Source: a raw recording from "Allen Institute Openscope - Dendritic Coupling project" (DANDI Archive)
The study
The project asks whether coupling between apical dendrites and cell bodies of cortical pyramidal neurons depends on how well visual input matches predictions. Mice were habituated to Gabor-patch sequences and natural movies, whose patterns were violated in later sessions.

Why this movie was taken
It is one of many recordings, not chosen for its content, and contains no violations. Awake head-fixed female mouse 662470 (Rbp4-Cre;Camk2a-tTA;Ai93, 85 days old), free to run on a wheel; primary visual cortex. Layer 5 pyramidal neurons express GCaMP6f (grey, brighter when calcium rises). Two-photon planes recorded simultaneously: left, nominal depth 16 µm, aimed at apical dendrites; right, 315 µm, aimed at cell bodies. Bright cells can ghost at the same spot in the other panel. Blank screen 0 to 9.8 s; then 'fixed' Gabor sequences to 50.2 s (four 0.3 s images, 0.3 s blank, every 1.5 s). Mean running speed is 0 cm/s until 22.5 s, up to 4 cm/s at 27.5 to 30 s, then 0 to 1. Motion-corrected and denoised by the authors; 9.5 Hz, three raw frames averaged (about 0.31 s per frame), so single images are barely resolved. Contrast is fixed but separate per panel, gamma 0.7; panels are shrunk and may be rotated or mirrored. Scale not recorded.

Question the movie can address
How does calcium signal in each plane behave over time, during blank screen, Gabor sequences and running?

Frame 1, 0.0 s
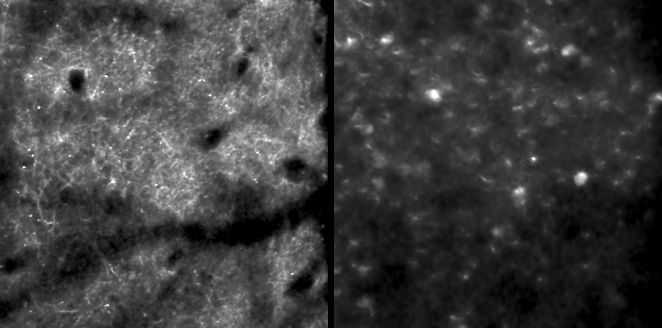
Layer 5 pyramidal neurons span the cortical depth: the cell body collects input on its basal dendrites, while a long apical trunk climbs to layer 1 and branches into a tuft that receives feedback and neuromodulatory input. Spikes can back-propagate up the trunk, and tuft input can trigger dendritic calcium spikes that promote burst firing, so the two ends may be active together or apart. GCaMP6f reports the calcium entering in either case, and the experiment follows both levels through a blank screen, predictable Gabor sequences and a little running.

Near the surface, a dense felt of fine, labelled processes with scattered bright points fits tuft branches, and perhaps spines or cross-cut dendrites. Unlabelled blood vessels interrupt it, a long one along the surface and smaller round ones probably diving into cortex. In the deep plane only a few compact bodies, probably somata, stand out among short process fragments and dim, blurred profiles, as expected if most cells are at low calcium.

The mouse is now still before a blank screen. One image cannot separate a neuron that is firing from one with high resting calcium or strong expression; only changes over time will. Nor can tufts here be matched to particular cell bodies.

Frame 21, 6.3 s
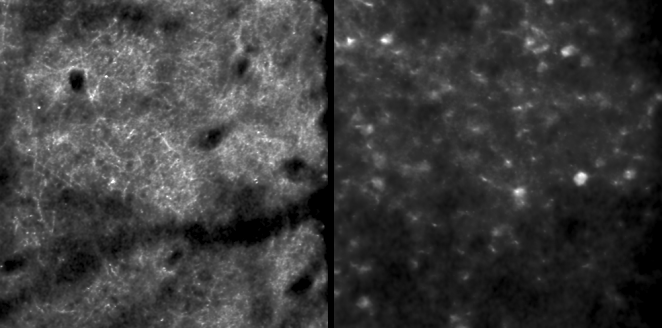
Layer 5 neurons fire spontaneously at both depths while the mouse sits still before a blank screen, and one tuft event has already come and gone. At 1.3 s separated tuft branches on both sides of the long surface vessel brighten. They peak at 1.6 s and lose half their signal within about 0.3 s. This shared, brief time course fits a dendritic calcium spike or back-propagating burst in one tuft, or in a few synchronous ones. A deep soma near a corner of the plane and a smaller deep profile peak in the same image. Either could belong to an active tuft or simply share its input, since nothing visibly joins the levels. Gabor patches and running cannot be the cause here.

Other deep cells keep their own times. One of the brightest at the start loses most of its signal within the first second and is faint by about 3 s, as calcium is pumped out and GCaMP6f releases it. A process at the plane's margin flashes at 0.9 s. A body near the lateral edge flares from 4.7 s, peaks at 5.0 s and is fading at 6.3 s, so it probably fired a brief burst.

The bright cell next to it barely changes, which fits strong expression or persistently high calcium better than a burst.

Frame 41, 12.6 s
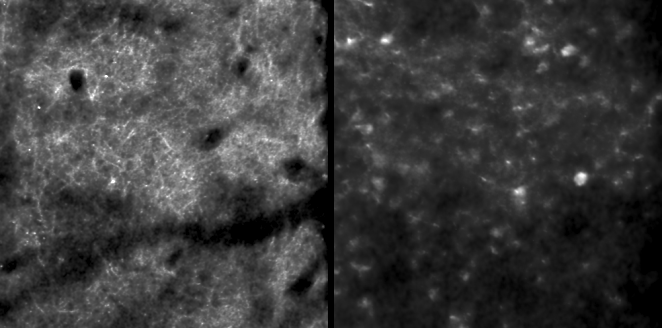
Layer 5 cells keep firing at their own times, and the start of the Gabor sequences at 9.8 s does not visibly recruit them together. With the screen still blank, two small deep structures flash at 6.6 to 6.9 s, one at the plane's margin and one beside the pair of bright bodies. A cell body away from the steadily bright cells follows, flaring by 7.3 s, dimming by 8.5 s and nearing its earlier level over the next few seconds. That fast rise and slower fall fit a brief burst followed by calcium clearance and GCaMP6f unbinding. The cell beside the steady bright one finishes its own decay. One soma in the upper cluster brightens slightly at 9.2 to 9.5 s, just before the first Gabor image.

A dimmer, blurred profile, probably a soma partly out of focus, brightens from 10.1 s, peaks at 10.4 s and is fading by 11.0 s. It follows Gabor onset, but similar events occurred without a stimulus, so one response cannot show visual drive.

The tuft felt keeps its overall level across stimulus onset, with no widespread dendritic calcium event. Sparse or orientation-selective responses could still be hidden by averaging over each 0.3 s image and by the density of the branches.

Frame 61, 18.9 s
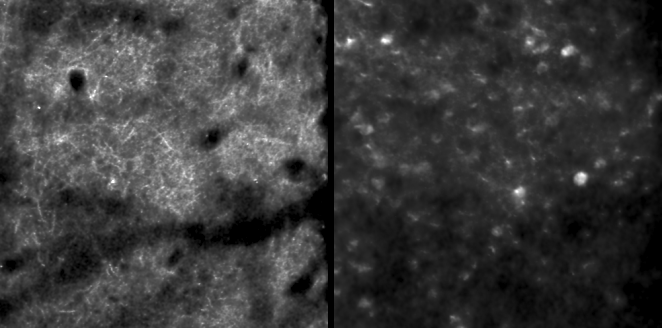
Two neighbouring layer 5 somata in the upper cluster brighten together once, while the other deep cells stay mostly quiet through about four Gabor sequences and the mouse sits still. Both rise at 13.9 s, peak at 14.2 s and are back near their earlier level by about 15 s. Such a small, matched transient fits a few spikes or a short burst in each cell, driven by shared input or coinciding by chance. It falls near the gap before the 14.3 s sequence, and the other gaps brought nothing alike, so a visual cause is not shown.

In the tuft plane, a process and a few fragments near the lateral edge light up at 14.2 to 14.5 s and fade in the next image. They could belong to one of the two somata or to another neuron, since no dendrite links them. The rest of the felt stays level, with no widespread dendritic event. A small, dim body beside the large, steadily bright cell drifts slightly upward, by an amount that a slight axial shift of the tissue could also cause.

The steady neighbour looks filled throughout, whereas some dim profiles are ring-like, as expected when GCaMP6f stays out of the nucleus. That favours heavy expression filling its nucleus, though blur could contribute.

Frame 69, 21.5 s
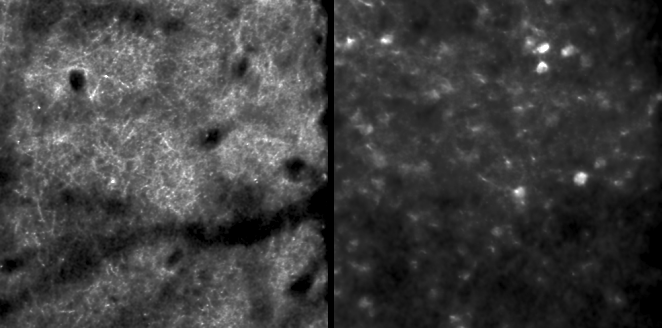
The same two neighbouring layer 5 cell bodies fire together again, far more strongly than at 14.2 s. The upper one is clearly rising by 20.2 s, while the lower still shows a faint ring. Both are bright by 20.5 s and at their height by 20.8 s, and both remain high at 21.5 s, so each probably fired a burst or short train. Their staggered rise suggests shared input rather than one event, though chance overlap is possible. A small, dim body farther off also brightens between 20.2 and 20.8 s. The rise falls near the gap between two Gabor sequences, as the smaller joint flare did, but most gaps brought neither, so visual drive is not established. The mouse is not yet running.

A third soma nearby, already bright at 18.9 s, slowly dims, as expected if calcium is clearing.

In the tuft plane, a compact spot beyond the long surface vessel lights up for one image at 20.5 s, together with the somata but with no visible link to them. A short process beside a round vessel also brightens but stays up, which fits a slight focal shift as well as activity. The surrounding felt stays level.

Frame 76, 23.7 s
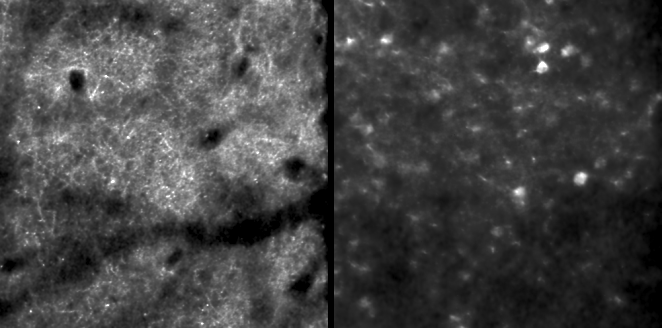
The two neighbouring layer 5 cells stay active together: both somata hold close to their 21.5 s brightness to 23.7 s, with no clear decay. Earlier flares faded noticeably within about a second, so a single burst each is now unlikely. Both cells are probably still firing, in a train or repeated bursts that replace calcium as it is cleared. The lower soma takes on a more pointed outline with a short process at its base, which could be calcium filling a proximal dendrite or a small focal shift. Their plateau spans more than one Gabor sequence without visible steps, although 0.3 s averaging could blur these and the brightest parts of both somata are at the display limit.

Recorded running speed is zero until 22.5 s, so the cells' rise preceded running. Afterwards only the small, dim body that rose with them at 20.8 s begins to brighten again, at 23.7 s. In the tuft, some fine branches fade while scattered points and upright processes sharpen by 23.7 s. A slight axial tissue shift explains this mixture better than a widespread dendritic calcium event.

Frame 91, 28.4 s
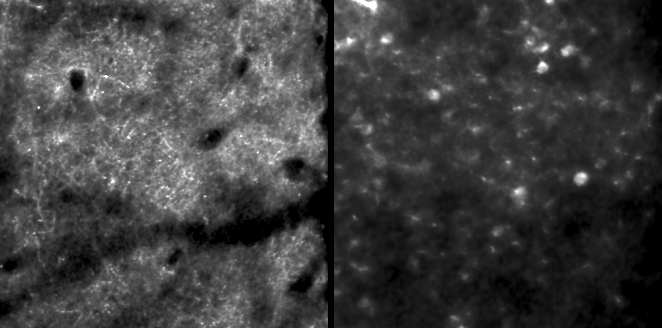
Individual layer 5 cells and single tuft branches become active at different moments, overlapping in places but with no shared wave. The soma that was bright when the recording began flares again by 24.6 s, stays bright to 26.8 s, then fades through 28.4 s. Repeated spikes probably sustained its calcium before clearance took over. The active pair partly separates: the upper soma dims by 25.2 s while the lower stays high. At 26.8 to 27.1 s the upper one brightens again as the lower reaches its own height, and both then decline. Shared input could therefore align them at times without locking their firing.

In the tuft plane, a connected set of branches near the lateral edge lights up at 26.8 s, barely visible at 26.5 s and gone by 27.8 s. It coincides with the pair's renewed rise, but its parent soma is unknown. A back-propagating burst or dendritic spike could cause it. In sparsely labelled V1 neurons only about 3% of tuft transients were confined to one branch [PMC6974354], so more of this tuft may be active outside the plane. Other short segments brighten at 25.9 and 27.8 s.

From 28.1 s a branched process or cell at the deep plane's margin becomes very bright. It coincides with faster running, but the same structure also flashed at 0.9 s in the still mouse, so no link is shown.

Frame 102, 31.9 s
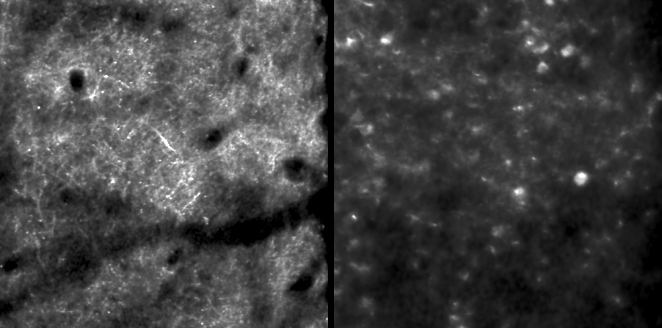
Layer 5 tuft branches light up locally twice while the earlier active somata wind down. At 30.0 s two short branches, one beside the central vessel and one beside the upper vessel, brighten for about one image, and a deep structure at the plane's lateral edge flashes with them. By 31.9 s a straight dendrite, faintly visible before, becomes brightly filled, and several short segments between it and the long surface vessel brighten too. Surrounding felt stays level, so in both cases calcium is probably entering a few branches through a dendritic spike or a back-propagating burst. A structure cut by the deep plane's margin begins to brighten at 31.9 s, but no dendrite joins it to the tuft.

The lower soma of the earlier pair dims, with a brief renewed rise at 30.9 s, and the cell that flared at 24.6 s nears its surroundings, as expected once clearance outpaces new spikes. The branched process at the other part of the margin has lost about half its signal by 29.0 s. A short deep process brightens at 30.9 s and peaks at 31.2 s.

Neither plane rose as a whole during the fastest running. These tuft events come as it ends or after it slows, so these cells show no clear running-linked drive here.

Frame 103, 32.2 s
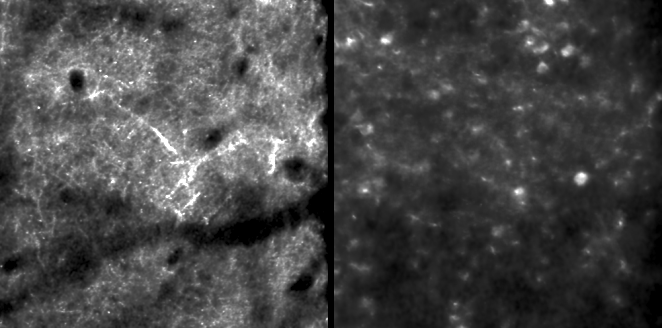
A layer 5 tuft is now undergoing a much wider calcium event, so the local activation I described at 31.9 s looks like its onset. Within one 0.3 s step, the straight dendrite brightens further and its line extends toward a round vessel. A long branch now lights up from near the surface vessel past the central vessel, and a process beside the lateral vessel, faint at 31.9 s, becomes intense, along with fragments farther laterally.

These segments diverge across a broad area while the felt between them rises only slightly, which fits many branches of one tuft better than general arousal or an axial shift. Nearly synchronous synaptic activation of several cells remains possible. A dendritic calcium spike, probably with a back-propagating burst, could fill so many branches this fast, but the frames cannot show where it began.

This time deep signals rise too. The structure cut by the deep plane's margin, already brightening at 31.9 s, reaches its height in this image, and a profile near another edge jumps with it. Neither has a bright counterpart at its own spot in the tuft plane, so ghosting is unlikely. Either could belong to the active tuft or share its input, since no dendrite links them. The rise falls near the blank gap between sequences, but a single event cannot establish visual drive.

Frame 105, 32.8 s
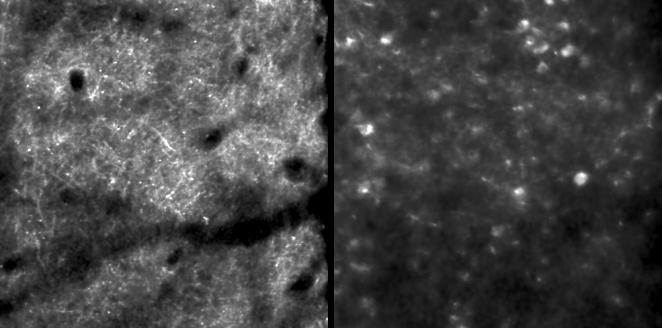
The tuft event ends almost as fast as it began: branches that lit together also fade together, clearly dimmer by 32.5 s and nearly lost in the felt by 32.8 s. This shared time course supports one brief event in one tuft, though several synchronous cells are not excluded. Thin dendrites have little volume for their membrane area, so they probably cleared calcium quickly, and GCaMP6f released it without prolonged spiking to replace it. The straight dendrite, active earliest, keeps a thin visible line, perhaps because it is thicker.

The marginal deep structure that peaked with the tuft fades more slowly, as a thicker compartment should. More layer 5 somata join as the tuft fades: one near the plane's edge, far from the earlier pair, brightens by 32.5 s and further by 32.8 s, and two in the upper cluster rise with it. The two cluster cells had begun to rise at 32.2 s, and somatic signals build slowly, so their later peaks do not rule out spikes back-propagating from them. The diffuse deep background is also at its highest so far at 32.5 s, from many weakly active processes or a slight tissue shift. A new Gabor sequence begins near 32.3 s, but visual drive needs repetition.

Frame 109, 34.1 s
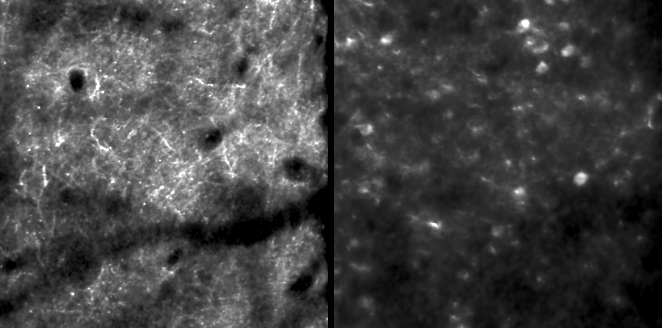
Layer 5 tuft branches are firing in separate groups within a second of each other. A small branched patch beside the lateral vessel lights up at 33.1 s and has largely faded by 33.5 s. At 33.8 s several processes on the opposite side brighten and stay bright to 34.1 s, when a second, wider set joins them around the central and upper vessels, while much of the felt between stays level. These staggered onsets suggest several tufts, or parts of them, receiving shared input, though spread within one tuft is possible.

This time somata rise alongside. The top cell of the upper cluster brightens at 33.8 s and a neighbour by 34.1 s, while a deep process becomes intense. Back-propagating bursts could link the levels, but no branch can be traced to these cells. The soma near the edge is already fading, consistent with a brief burst.

A Gabor sequence starts near 33.8 s, but most earlier onsets brought no such activity, so arousal or spontaneous input is equally plausible.

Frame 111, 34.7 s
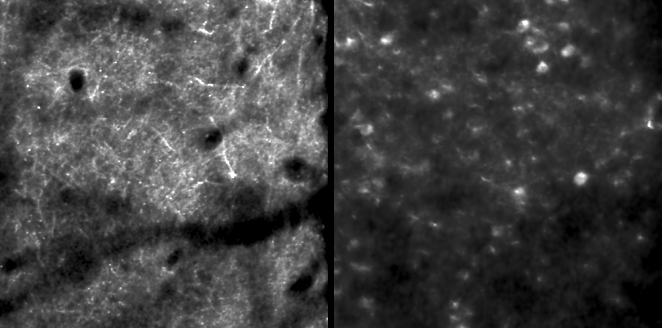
The second group of tuft branches reaches its peak and then starts clearing calcium, while the first group, on the opposite side, has already faded by 34.4 s. At that moment the processes beside the upper and central vessels and a long, thin one near the lateral vessel brighten together. By 34.7 s all have dimmed, the thin one most. This common rise and fall favours one tuft, or a few synchronous ones, over separate local events. A dendritic calcium spike or back-propagating burst would explain it. The process passing the central vessel keeps a bright knob at its end, perhaps where a thicker dendrite turns down out of the plane.

The deep cells follow no single time course. The intense process collapses by 34.4 s and the top cell of the upper cluster dims, yet a process at the plane's margin brightens at 34.4 s and a separate, probably somatic profile by 34.7 s. The top cell rose before this tuft peak, so it could be a parent, but no continuous dendrite shows that.

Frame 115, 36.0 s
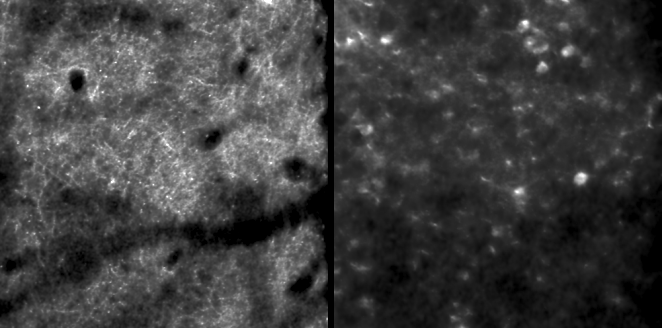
The layer 5 tuft event ends quickly: most of the bright branches lose the bulk of their signal by 35.0 s and sink almost into the felt by 35.3 s. Branches around the upper and central vessels fade together, including the knobbed process, which supports the earlier reading of one brief event in one tuft or a few synchronous ones. No sustained spiking appears to be refilling them. A few segments remain as thin lines, probably from residual calcium or higher resting fluorescence.

The deep marginal process and the probable soma that brightened at 34.7 s also dim over the next few frames. The lower cell of the upper cluster instead brightens again at 35.3 s, with no visible tuft partner, stays up to 35.7 s and dims by 36.0 s, so somatic activity again follows its own course.

A Gabor sequence begins near 35.3 s without another widespread tuft event, which weakens a simple onset-driven explanation. Only a structure cut by the tuft plane's edge brightens at 35.7 s and stays bright at 36.0 s, when a short deep process and a structure at the deep margin also light up; no visible link joins them.

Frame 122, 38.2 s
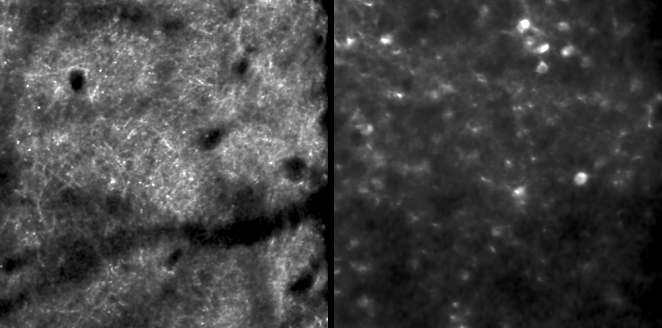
Part of the layer 5 tuft that fired at 34.4 s fires again, together with the same deep process. Between 36.6 and 37.2 s, separated branches on both sides of the upper vessel and a thin process farther down light up. They peak near 37.6 s, dim sharply by 37.9 s and almost rejoin the felt by 38.2 s. About nine tenths of the area active now was active at 34.4 s, but the knobbed process past the central vessel and the long thin one near the lateral vessel stay dark. The repeated set therefore behaves as one unit, probably branches of one tuft, and the earlier event must have included other tufts or parts of one.

The marginal deep process brightens by 37.2 s, peaks with these branches and dims by 37.9 s, as it did around 34.4 s. It could be the trunk or another dendrite of the same neuron, or belong to a partner with shared input. Somata in the upper cluster brighten by 37.2 s too, and one stays bright longer, as expected from slower clearance or continued spiking. The cluster's top cell has its strongest rise at 38.2 s, after the tuft fades.

A Gabor sequence starts near 36.8 s, so visual drive is possible, but many earlier starts evoked no such event.

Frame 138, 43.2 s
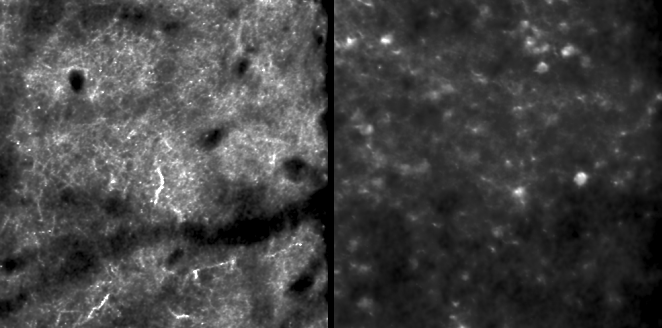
Layer 5 activity first subsides at both levels, then a new tuft event fires with little somatic company. In the upper cluster, the top cell dims by 39.1 s, while two cells below it stay bright or brighten to 39.8 s. All three are fainter by 40.7 s. The middle one keeps falling, so its spiking probably stopped, but the lowest stays partly lit to 42.6 s and the top brightens slightly again at 41.3 s, as occasional spikes would allow. Branches at the tuft plane's edge are lit at 38.8 and 39.1 s. A small deep point brightens strongly only at 39.1 s and lasts to 39.4 s. It lies near the same spot, but its later onset argues against a simple ghost.

By 43.2 s, branches absent or barely traceable at 42.3 s are intense on both sides of the long surface vessel, while the felt stays level. A dendritic calcium spike or back-propagating burst in one tuft could explain this, as could a few synchronous tufts. No deep soma flares strongly, although a structure cut by the deep plane's margin begins to brighten. The parent may lie outside the plane.

A Gabor sequence starts near 42.8 s, but those near 39.8 and 41.3 s brought no visible counterpart.

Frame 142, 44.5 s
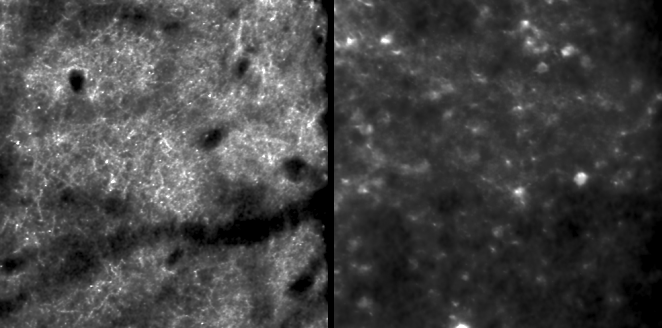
The layer 5 tuft event is over within about 0.7 s: branches on both sides of the long surface vessel dim together by 43.6 s and are mostly lost in the felt by 43.9 s. This shared decay again fits one brief event in one tuft, or in a few synchronous ones, followed by fast clearance from thin dendrites. Only faint lines remain, along the curved branch for example.

The deep structure cut by the plane's margin, possibly a soma, brightens strongly by 43.6 s and keeps rising to 44.5 s. A burst shared by both levels could start a brief tuft signal and a longer somatic one, but a rise lasting beyond the tuft event needs further spikes, and no dendrite connects them.

Other deep cells follow their own times. A dim, blurred soma brightens at 43.2 to 43.6 s, and a small structure near the plane's edge flashes at 44.2 s. In the upper cluster, the lower cell fades by 43.9 s, while the top cell brightens to 44.5 s. Small spots near the lateral vessel and tissue edge also brighten then, either from new local activity or a slight focal shift.

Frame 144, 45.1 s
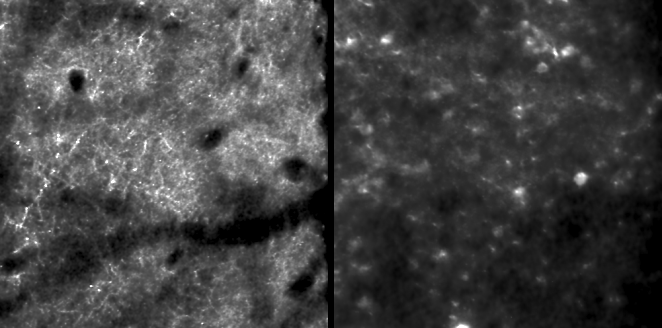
Another set of layer 5 tuft processes becomes active, only about a second after the last event faded. By 44.8 s a long, beaded process on the side away from the central vessel lights up along most of its length towards the surface vessel, together with a separate straight segment and fragments beyond. Most stay bright at 45.1 s, when a short branch in the upper tuft plane strengthens. Their near-synchronous onset, with the surrounding felt level, fits a dendritic calcium spike or back-propagating burst in one tuft or a few. The beads could be spines or swellings along a dendrite, or boutons if this is a layer 5 axon.

Deep activity is again mixed. The upper cluster's top cell dims, a small isolated profile brightens by 44.8 s and persists, and a short process beside the cluster becomes intense at 45.1 s. The marginal structure was already bright, so it does not mark this new onset. No visible dendrite links any of these to the tuft processes.

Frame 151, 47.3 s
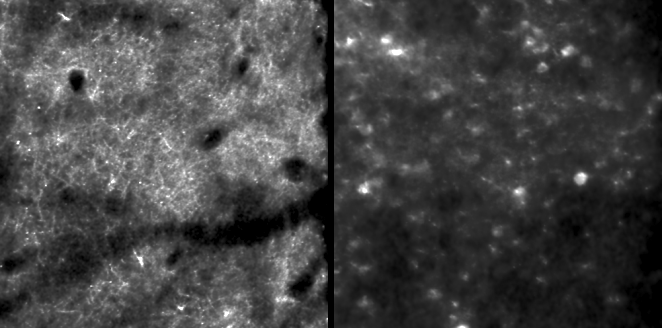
The last tuft event clears quickly, and after a short lull new sets of layer 5 processes fire at both depths. The beaded process has largely lost its signal by 45.4 s and is back in the felt by 45.8 s. The intense deep process beside the upper cluster and the small isolated profile fade with it. A single tuft process beside the vessel on the far side of the long surface vessel then flares at 46.4 s and is gone by 47.0 s. The cluster's lowest cell brightens from 46.1 s and peaks at 46.4 s too, without a visible link, so the match may be chance.

At 47.0 s, short tuft segments light up beyond the long surface vessel and far away near the opposite edge. They strengthen by 47.3 s, when a deep process or flattened soma beside the pair of bright bodies flares abruptly and a second probable soma rises. No superficial structure of similar brightness lies at either position, so these deep flares are unlikely to be ghosts. A shared burst could link the levels, but two cells with common input fit equally well. The tuft rise falls near the blank gap before the 47.3 s sequence, arguing against a response to that onset.

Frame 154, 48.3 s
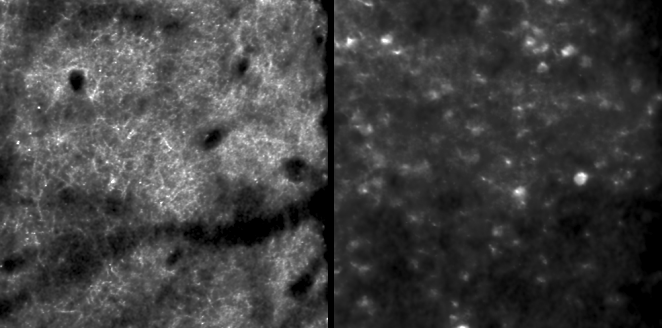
The latest activity ends at both depths, with layer 5 tuft processes clearing calcium ahead of the deep cells. Most short tuft segments beyond the long surface vessel lose their signal by 47.7 s. The one near the opposite edge is still thinly visible then, and is back in the felt by 48.0 s. The flattened deep structure beside the bright pair dims in steps and keeps a small bright core at 48.3 s, while the second probable soma falls quickly to a faint profile by 48.0 s. Each probably fired one brief burst, without enough later spiking to refill it. Thin branches have more membrane per volume, so they should clear faster than a soma. One neuron active at both levels would therefore look like this, but so would separate cells with common input.

The decay runs through the Gabor sequence that began near 47.3 s. No new soma or tuft flares during it, and the upper cluster holds steady, so these images bring no visible population response.

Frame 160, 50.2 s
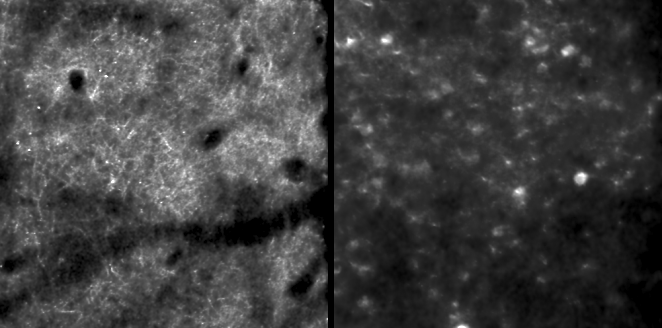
A last brief calcium event runs through layer 5 tuft branches, and the tuft then falls quiet as the Gabor sequences end, while one deep structure becomes active again. By 48.6 s a branched, beaded process beyond the long surface vessel lights up, while a straight dendrite beside the lateral vessel only begins to rise. By 48.9 s the straight dendrite is brightest, and by 49.2 s nearly all of this signal has sunk into the level felt. The staggered peaks suggest separate tufts with shared input, or activity reaching parts of one tuft at slightly different times.

A small deep structure near the plane's edge, a cell or process, rises at 48.6 s, peaks at 48.9 s and fades over the next few frames, and a soma in the upper cluster brightens modestly at 48.6 s. A burst could link either to the tuft, but nothing visibly joins them. The structure cut by the deep plane's margin, fading until 49.2 s, brightens again at 49.5 to 49.9 s with no tuft partner, probably through renewed spiking.

The tuft rise begins near the blank gap before the 48.8 s sequence, so a response to that onset is unlikely. The lowest cell of the upper cluster dims, probably as it clears calcium.

